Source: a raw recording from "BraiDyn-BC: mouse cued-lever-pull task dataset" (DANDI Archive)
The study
The collection links cortex-wide calcium activity to movement and behavioural change while 25 head-fixed mice learn, over 15 sessions, to pull a lever after a tone for water. The same mice were also imaged at rest and, after training, under anaesthesia during sensory stimulation.

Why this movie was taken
It is one of the sensory-stimulation recordings, not chosen for its content. Male mouse VG1-GC#85 (VGluT1-Cre::Ai162, 129 days old) expresses GCaMP6s in excitatory neurons; the dorsal cortex is imaged through intact skull, giving population signals, not single cells. Olfactory bulbs are at top, visual cortex at bottom, left hemisphere on the left (the picture may be rotated or mirrored). Left panel: blue-excited fluorescence, fixed contrast. Right panel: blue minus violet dF/F against each pixel's 25th percentile in the clip, -3.1% (black) to +16.0% (white); brighter means more active, though some blood-flow signal remains on vessels. Stimuli: flashing light to the left eye 3.8-4.8, 32.3-33.3 and from 59.3 s (cut off by the clip's end); white noise 12.4-13.4 and 41.8-42.8 s; right whisker pad stimulation 21.9-22.9 and 50.8-51.8 s. The clip covers 0-59.4 s in 199 frames, about 0.3 s apart, each averaging 9 raw frames, so faster changes are blurred. Bleaching was not corrected; spatial scale is not recorded; there is no behavioural video.

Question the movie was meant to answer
Does cortical activity change around each type of stimulus, where and when, and what activity occurs outside the stimulus times?

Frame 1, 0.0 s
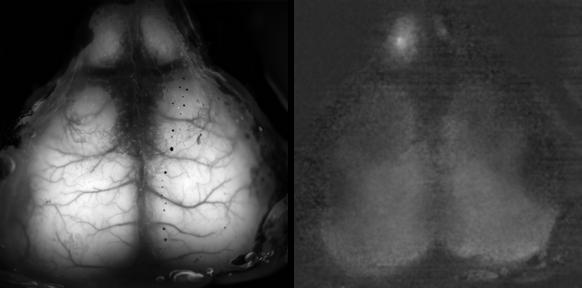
The excitatory neurons of an anaesthetised mouse's dorsal cortex are being read out through intact skull. GCaMP6s in VGluT1-lineage cells brightens as calcium enters during firing, so each pixel pools many cell bodies, dendrites and axons, and its slow decay outlasts the spikes. The paired olfactory bulbs lie in front, followed by frontal and motor, somatosensory, retrosplenial and visual cortex; blood in the midline sinus and branching surface vessels absorbs light and appears dark.

Sensory signals normally reach cortex through thalamic relays, largely crossed for eye and whiskers. Left-eye flashes should therefore favour right visual cortex and right-whisker stimulation left barrel cortex, while noise should engage auditory cortex, near the lateral edge of this view. Anaesthesia typically weakens spread beyond primary areas and favours slow, synchronous spontaneous waves.

No stimulus has yet been given, but the system is not silent. One olfactory bulb, labelled left, has a strong focal signal while its partner shows only a faint patch; mitral and tufted cells there are probably responding to inhaled odour or firing spontaneously. Both posterior hemispheres sit modestly and diffusely above their low baseline, more than frontolateral cortex, which suggests weak shared ongoing activity, although unbleached indicator early in the clip could contribute.

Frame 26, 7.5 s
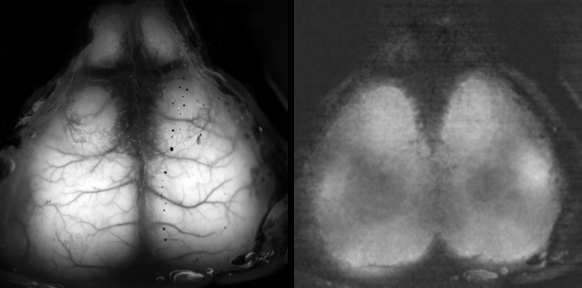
Cortex alternates between near silence and bilateral surges, with a two-stage visual response between two of them. The opening posterior signal was gone by 1.2 s, too fast for bleaching, so it was more likely the tail of an earlier wave. At 2.4 s only a small patch of right parietal-somatosensory cortex stood out. By 3.3 s, before the flash, frontal-motor and left lateral neurons were active, and by 3.6 s both hemispheres were, least in paired central patches, the right one close to that earlier focus. This resembles a spontaneous anaesthesia slow wave, probably an up state of recurrent firing.

The flash began as that wave peaked. Visual cortex stood out from 4.2 s, about 0.4 s into the flash, and the right side stayed ahead, as crossed input predicts. At 5.7-6.0 s, about 1 s after the flash ended, left visual activity doubled and both areas became equally intense while most other cortex was quiet. In awake mice a brief flash also causes a long-delayed reactivation of visual cortex (PMC4537103), so this late stage is probably recurrent activity or rebound. Callosal drive may help recruit the left side, although in rats it needs ipsilateral thalamic input to do so (PMC7171107).

From 6.6 s a new wave began frontally, and by 7.5 s it was strong there and in right lateral cortex, merging with the still-active visual areas. The left bulb faded gradually, independently of these surges.

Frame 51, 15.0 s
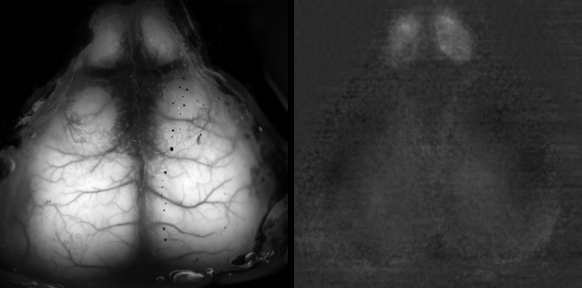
Spontaneous slow waves still dominate the cortex, but the noise may have added a small auditory response to one of them. The visual areas and right lateral cortex faded last, and cortex was quiet by 9.3 s. Excitatory neurons in both frontal-motor areas and right lateral cortex led again at 9.6-9.9 s, and posterior cortex followed about half a second later, so the wave was cortex-wide at 10.5 s and weak by 11.4 s. The next one started frontally at 12.0 s, peaked cortex-wide at 13.2 s and faded from frontolateral cortex first, leaving medial and posterior activity at 13.8 s. This front-to-back order fits travelling up states, as reported in other anaesthetised mice (PMC5401891).

Frontal cortex was already rising before the noise began at 12.4 s, so sound did not start this wave. However, from 13.2 s a small patch at the extreme left posterolateral rim became active, stronger relative to its neighbours than in the preceding waves, and it was still visible at 14.1 s. It lies where auditory cortex would enter this view, so it is probably sound-evoked, though one trial cannot prove it.

By 15.0 s cortex was nearly silent, yet both bulbs were active. The right bulb had risen by 11.4 s, before the noise, and the left joined around 13.8 s, so their drive is probably local or olfactory.

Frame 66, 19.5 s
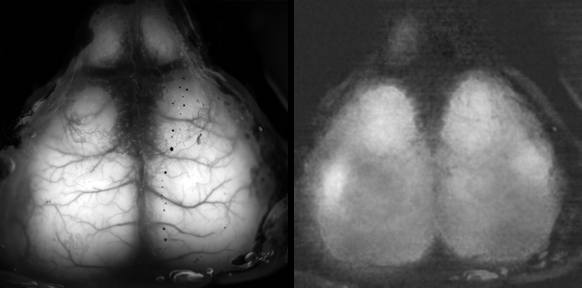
The cortex produces two more spontaneous up states with no stimulus present, and their sequence is clearer. From silence at 15.6 s, excitatory neurons in both frontal-motor areas became active by 15.9 s and visual cortex about half a second later. By 16.5 s both hemispheres were active, least in right lateral cortex and the left central patch. By 17.4 s the signal had weakened, first laterally, and remained mainly medial and posterior; by 18.0 s it was nearly gone.

At 18.6 s right parietal-somatosensory cortex lit up focally, with a fainter left counterpart. At 18.9 s frontal-motor and lateral cortex on both sides took over, and posterior cortex joined only by 19.5 s, when those central sites no longer stood out. The same order, central patch then frontal then posterior, occurred at 2.4–3.6 s. Front-to-back spread therefore describes the rise of these waves, while a central site can be active just before it. Neurons there may fire first and then enter adaptation, or may simply become excitable early.

The intense left lateral focus, probably lateral somatosensory cortex, precedes whisker stimulation, so a later signal there need not be evoked. Both bulbs faded by 18.0 s; only the left had revived by 19.5 s.

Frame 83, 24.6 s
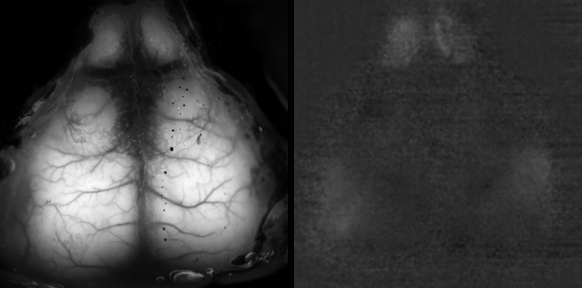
A strong bilateral up state that started just before the right-whisker stimulus probably carries a barrel-cortex response inside it. The 19.5 s wave had faded to near silence by 21.3 s. At 21.6 s, before the stimulus at 21.9 s, excitatory neurons in right lateral cortex were already strongly active, the uncrossed side, so the stimulus did not start this wave. It spread medially, and by 22.2 s both hemispheres were active, still more strongly in right lateral and medial frontal cortex. Both visual areas and a sharply bounded right central patch were least active.

Left posterolateral cortex was weak at 21.9 s, then rose steeply within about 0.3 s of stimulus onset and peaked at 22.5-22.8 s, farther back than the 19.5 s focus, while the right side weakened. That site outlasted most of the wave at 23.7 s. Timing, side and position fit crossed whisker input to barrel cortex. However, right lateral cortex also lingered, and the left rise could partly be the wave reaching the other hemisphere, so one trial leaves the size of the evoked part uncertain.

By 24.6 s only faint lateral activity remains. The left bulb stayed active throughout; the right returned from 22.8 s, continuing their independence from cortex.

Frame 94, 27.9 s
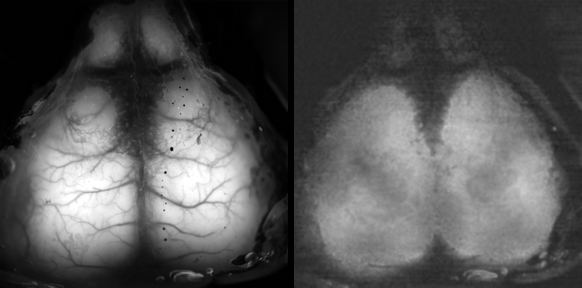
The cortex sinks into its deepest quiet period so far, then produces a spontaneous, nearly cortex-wide up state with no stimulus present. The lateral remnants of the whisker-period wave had faded by 25.2 s. At 25.8 s paired parietal-somatosensory patches became weakly active together, then dimmed by 26.7 s as surrounding cortex fell below baseline. This is probably a synchronous down state with residual calcium clearing, though imperfectly corrected blood absorption could deepen it.

At 27.3 s excitatory neurons in both frontal-motor areas became active while posterior cortex stayed dark; by 27.9 s both hemispheres were active back to visual cortex. The rise again ran front to back, taking about 0.4 s, and the central patches were the weakest sites at 27.6 s. They were active first here too, but the gap of over a second leaves their role as a trigger uncertain. The longer pause did not yield a stronger wave: its peak, about 7% dF/F averaged over cortex, is below those of the two preceding surges. Longer recovery from adaptation therefore does not by itself set how strongly the network fires.

Both bulbs faded to faint signals and did not join the surge.

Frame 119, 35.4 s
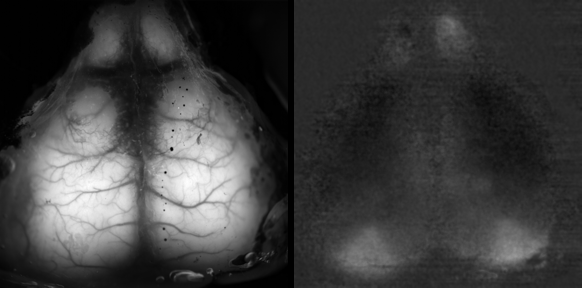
The second left-eye flash gives the clearest sensory response so far, arriving after one more spontaneous up state. The 27.9 s wave had shrunk to lateral remnants by 29.1 s. Frontal-motor and lateral neurons started the next one at 29.4 s; it peaked around 30.0-30.3 s, most strongly in right lateral cortex, and cortex was nearly silent by 31.8 s.

At 32.1 s, just before the flash, both frontal-motor areas rose again but the activity stalled there. By 32.7 s, 0.4 s into the flash, that frontal signal was fading while right visual cortex had become active, well ahead of the left, as crossed input predicts. Left visual and medial cortex followed, and the response peaked at 33.6 s, still stronger on the right. This peak follows flash offset, so stray light cannot explain it. At 34.2 s right visual cortex kept an intense focus while a medial strip was active into frontal cortex and frontolateral cortex stayed quiet. Left visual activity then levelled off at 34.5-34.8 s while its surroundings kept falling, so by 35.4 s the two sides were nearly equal. This repeats the late bilateral stage at 6.3 s and supports flash-triggered recurrent activity or rebound, prolonged by slow GCaMP6s decay. The medial strip resembles earlier waves' late phase, so the wave that began frontally before the flash may contribute.

The right bulb revived by 31.8 s, before the flash.

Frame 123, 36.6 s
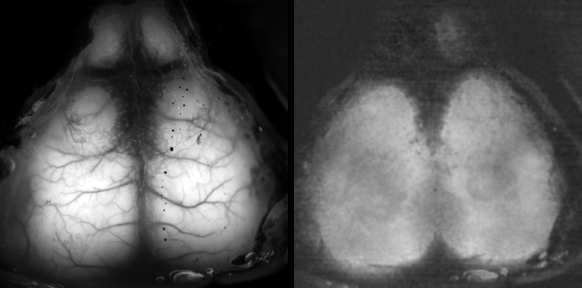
The cortex goes from the fading visual response into a nearly cortex-wide up state, the clearest case so far of a wave starting centrally. By 35.7 s both visual areas were dimming, consistent with slow GCaMP6s decay, while frontolateral cortex stayed below baseline. At 36.0 s paired parietal-somatosensory patches led, with weaker posterior activity. By 36.3 s excitatory neurons across both hemispheres were active, and at 36.6 s frontal, lateral and posterior cortex had brightened further, while zones overlapping the lateral parts of those patches lagged behind.

With no quiet gap, this strengthens the idea that the central patches can trigger a wave, probably through recurrent and callosal excitation, and then adapt or become inhibited early. A shared thalamic drive could also recruit both sides together.

This wave began about 2.7 s after the flash ended, so it is probably spontaneous. The wave that followed the first flash began sooner, about 1.8 s after its end, so the two delays do not match well, and any resetting of the rhythm by the flash remains a guess.

The right bulb fluctuates without joining.

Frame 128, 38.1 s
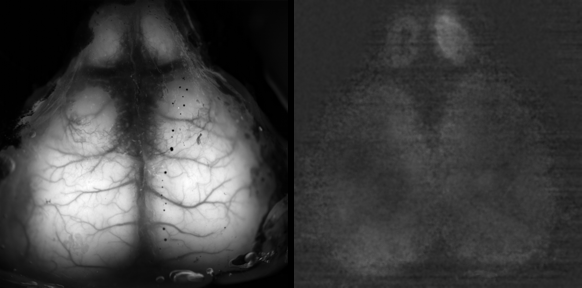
The up state collapses across both hemispheres within about 1.2 s, and no stimulus accounts for its end. Excitatory neurons were still strongly active at 36.9 s, especially in left frontal-motor and left visual cortex. Activity then fell almost everywhere together, leaving only faint traces by 38.1 s. Recurrent firing probably stops through adaptation, synaptic depression or inhibition, with slow GCaMP6s decay stretching the apparent fall.

The central somatosensory zones, most clearly the left, stayed weakest, while left medial frontal and posterior cortex faded last. This fits early recruitment followed by early shutdown, although a smaller peak there would also leave less signal. Posterior midline cortex, probably retrosplenial, was also relatively weak, unlike the medial strip after the flash.

The right bulb strengthened as cortex fell silent, and a weaker ring appeared in the left, supporting their separate drive. Their frame-to-frame fluctuations could reflect breathing, but sampling is too slow to establish this.

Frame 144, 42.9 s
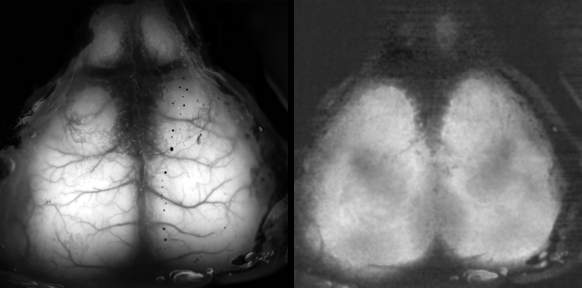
The cortex completes one spontaneous up state, falls silent, then enters a strong bilateral surge that starts within half a second of the second noise. At 39.0 s excitatory neurons were most active in frontal-motor and right lateral cortex; by 39.3 s the wave filled posterior cortex too, again front-to-back during the rise, and by 41.4 s it was gone.

At 42.0 s, about 0.2 s into the noise, frontolateral cortex was below baseline while paired parietal patches were faintly active. Medial and posterior cortex followed at 42.3 s and frontal-motor cortex only at 42.6-42.9 s, so this wave spread outward from the centre. By 42.9 s both hemispheres were intensely active, least in the central somatosensory zones and posterior midline cortex. A small patch at the extreme left posterolateral rim, also seen with the first noise, was active from 42.3 s and again stood out more than in waves without sound. Its position and repetition suggest an auditory response. The whole wave may be sound-triggered too, unlike the first, which began before its noise: in deep isoflurane anaesthesia, sounds evoke bursts even in mouse visual cortex (PMC3504086). The roughly 3 s rhythm could still explain the timing.

The bulbs did not share the surge; part of the left was below baseline as it began, and the right was weak.

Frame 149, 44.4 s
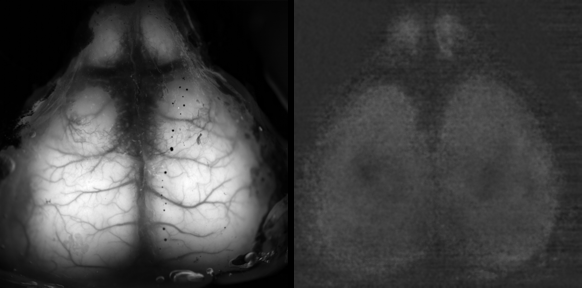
The noise-period up state reaches its frontal peak and then shuts down across both hemispheres. At 43.2 s, about 0.4 s after noise offset, excitatory neurons in both frontal-motor areas were still gaining activity while posterior cortex was already dimming. Frontal cortex therefore peaked last here, so the front-to-back order of earlier waves is not a fixed rule. From 43.5 s the signal fell smoothly almost everywhere, to about a fifth of its peak by 44.4 s. That shared decline probably reflects network-wide loss of recurrent firing, with slow GCaMP6s calcium unbinding setting much of the visible pace.

The central somatosensory zones stayed weakest, especially a small left core, consistent with early shutdown or weaker recruitment. The patch at the extreme left posterolateral rim was still visible at 43.2-43.5 s and faded with the rest. It is the only local sign of an auditory response, and whether sound also triggered the whole wave remains unresolved.

The left bulb rose at 43.2 s alongside the right, and both, despite fluctuating, stay active as cortex falls silent, again suggesting largely separate drive.

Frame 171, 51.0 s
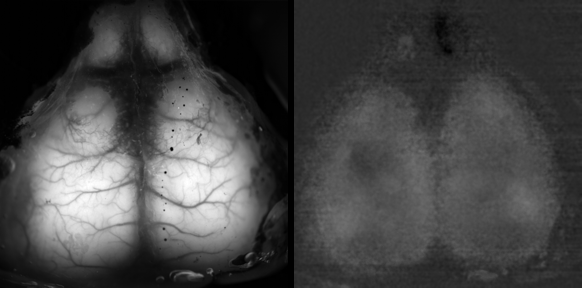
The cortex drops into a long, deep quiet period broken only by failed starts, produces one strong spontaneous up state, and is active again as right-whisker stimulation begins. As the noise-period wave faded, right posterolateral and right medial frontal neurons revived on their own at 44.7 s. At 45.9 s both frontal-motor areas rose weakly, as at the start of earlier waves, but the activity did not spread and died out by 46.8 s. Posterior cortex sank below baseline through 47.7 s, probably a sustained down state too unresponsive to recruit, perhaps deepened by imperfectly corrected blood absorption. A faint right parietal spot at 47.7 s hints at another central start.

At 48.0 s medial cortex led slightly, by 48.6 s both hemispheres were strongly active, least in the central zones, and by 49.8 s only weak activity remained. The gap of nearly 6 s between surges shows that the 3 s rhythm invoked earlier is irregular.

A faint right posterolateral focus was present at 50.7 s, around stimulus onset. That site was active at 44.7-45.6 s without stimulation and is uncrossed, so it is not good evidence of a whisker response. At 51.0 s, 0.2 s into stimulation, activity has risen across both hemispheres, and left posterolateral cortex, silent at 50.7 s, has risen most and now matches the right. The right bulb is below baseline, uncoupled from the surge.

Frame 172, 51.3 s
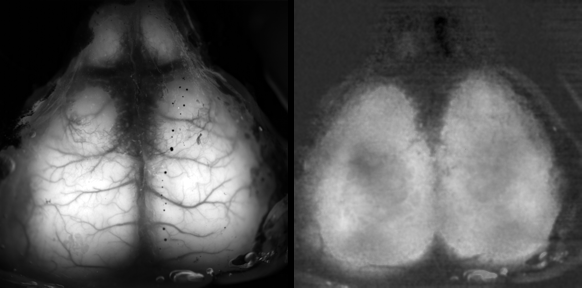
The up state that began at whisker-stimulus onset becomes nearly cortex-wide within one 0.3 s frame, and the side expected from crossed whisker input now leads locally. About 0.5 s into right-whisker stimulation, excitatory neurons across both hemispheres are strongly active, with the peak in left posterolateral cortex. That site had drawn level with its right counterpart by 51.0 s and has now overtaken it; the right focus has largely merged into the general rise.

Left posterolateral cortex also peaked during the first whisker stimulus, at 22.8 s, so this repeat strengthens the case for a crossed response, probably in or near barrel cortex, riding on the wave. The first wave was under way before its stimulus, whereas this general rise came only with the stimulus, so triggering is possible here. It stays open, since a spontaneous surge ended only about 2 s earlier and waves recur at similar intervals.

The central somatosensory zones lag again, especially the left core, so whisker input does not abolish their weak recruitment. The bulbs do not join, and part of the right stays below baseline.

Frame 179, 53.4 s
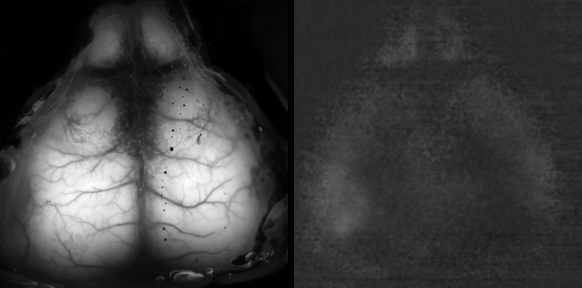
Left posterolateral cortex now gives the clearest whisker response of the movie, standing well above the up state around it. At 51.6 s, still within right-whisker stimulation, most of both hemispheres reached their peak, but this crossed site rose to the top of the display range and stayed there at 51.9 s, as surrounding cortex was already fading. Thalamic input to barrel cortex, amplified by local recurrent excitation, probably explains it. A weaker right lateral strip could reflect callosal spread or the wave itself.

The bilateral wave then collapsed, while the left focus persisted faintly to 53.4 s, 1.6 s after stimulus offset, longest at its posterior end. Slow GCaMP6s decay from a larger calcium load could produce this tail without continued firing. The adjoining left central core stayed weak throughout, so strong drive next door did not recruit it.

The left bulb revived by 51.9 s and, after a dip, both were active at 53.4 s as cortex quietened.

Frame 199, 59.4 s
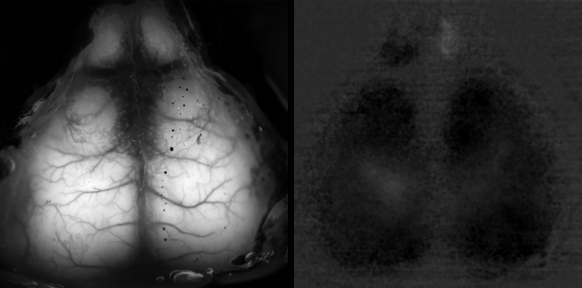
The cortex enters its longest and deepest quiet period of the movie, about 8 s after the whisker-period surge peaked, and no new up state appears. The left whisker focus was only a trace by 54.3 s. Excitatory neurons then fell below baseline across both hemispheres, furthest on the right. This is probably a prolonged down state following strong recruitment, though delayed blood-volume changes and uncorrected bleaching could deepen it.

Left parietal-somatosensory cortex was weakly active at 56.4 and 57.3 s but faded by 58.5 s without a wave. This tempers the 36.6 s trigger idea: central activity alone is not enough, perhaps because surrounding cortex was not yet excitable. At 59.4 s the patch returned more strongly, with a faint right counterpart, possibly another wave's start.

The flash began only 0.1 s earlier and visual cortex is still dark, so a third visual response cannot be judged. The right bulb became active by 58.5 s while part of the left stayed below baseline, so the two bulbs differ from each other as well as from cortex.

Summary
Excitatory neurons in this anaesthetised cortex fire mainly in shared spontaneous up states, probably sustained by recurrent and callosal excitation and ended by adaptation, synaptic depression or inhibition. GCaMP6s reports the pooled calcium and stretches each decline. Bilateral surges peaked roughly every 3 s early on (3.9, 7.2, 10.5, 13.2, 16.8, 19.8, 22.5 s), then less regularly (27.9, 30.0, 33.6, 36.6, 39.3, 42.9, 48.6, 51.6 s). Between them cortex fell nearly silent, as at 24.6 s, with deeper quiet around 26.7 s, 46.5–47.7 s and from about 54 s to the end. Many waves rose from frontal-motor to visual cortex in about half a second (9.6, 15.9, 27.3 s), others from parietal-somatosensory patches outward (36.0, 42.0 s) or from right lateral cortex (21.6 s), so no single route is fixed. Some frontal rises failed to spread (45.9 s). Flashes brought visual responses in two stages, and right-whisker stimulation brought a left posterolateral peak (22.5–22.8, 51.6–51.9 s). The olfactory bulbs fluctuated largely independently of cortex, and often of each other.

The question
The movie answers it partly. Both complete flashes activated visual cortex about 0.4 s after onset, stronger on the crossed right side (4.2–5.4, 32.7–34.2 s), then left both sides nearly equal (6.0, 35.4 s). Right-whisker stimulation gave a crossed left posterolateral focus at 22.5–22.8 s and, most clearly, 51.6–51.9 s, fading by about 54 s. Both noises overlapped surges (peaks 13.2, 42.9 s); within each, a small patch at the extreme left posterolateral rim stood out more than in any other surge, a probable but weak auditory response. The third flash began too late to judge. Outside stimuli, cortex-wide up states (16.8, 27.9, 36.6, 48.6 s), silences and bulb activity dominate. Two repeats per stimulus cannot separate triggered waves from coincidence.

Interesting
1. Paired parietal-somatosensory patches sometimes activate before a wave (2.4, 18.6, 25.8, 36.0 s). They were then weaker than their surroundings in the waves at 3.6 and 27.6 s, but about level with them at 19.8 and 36.6 s. They may help start waves and then adapt. Early activation is fairly clear; a causal role is doubtful, because the left patch activated at 56.4–57.3 s without a wave. Faster imaging plus local optogenetic silencing or excitation would test it.

2. Sensory input may trigger some up states but did not start all that overlapped it. The first noise and first whisker waves were under way before their stimuli, whereas the second of each began within about half a second of onset. Waves followed the flashes after unequal delays (1.8 and 2.7 s from offset). Sounds can evoke widespread bursts under deep isoflurane (PMC3504086), but confidence here is low, given the spontaneous rhythm. Many randomly timed stimuli, with blank trials and sorting by cortical state, would test this.

3. The bulbs rise and fall apart from cortical waves, and at 59.4 s the right was active while part of the left lay below baseline. Unequal nasal airflow could drive them, but in rats spontaneous bulb firing survives olfactory nerve block (PMC3166066), so intrinsic or centrifugal drive is also possible. Separation from cortex is fairly secure; the cause is speculative. Recording breathing with faster imaging, and blocking each nostril, would test it.

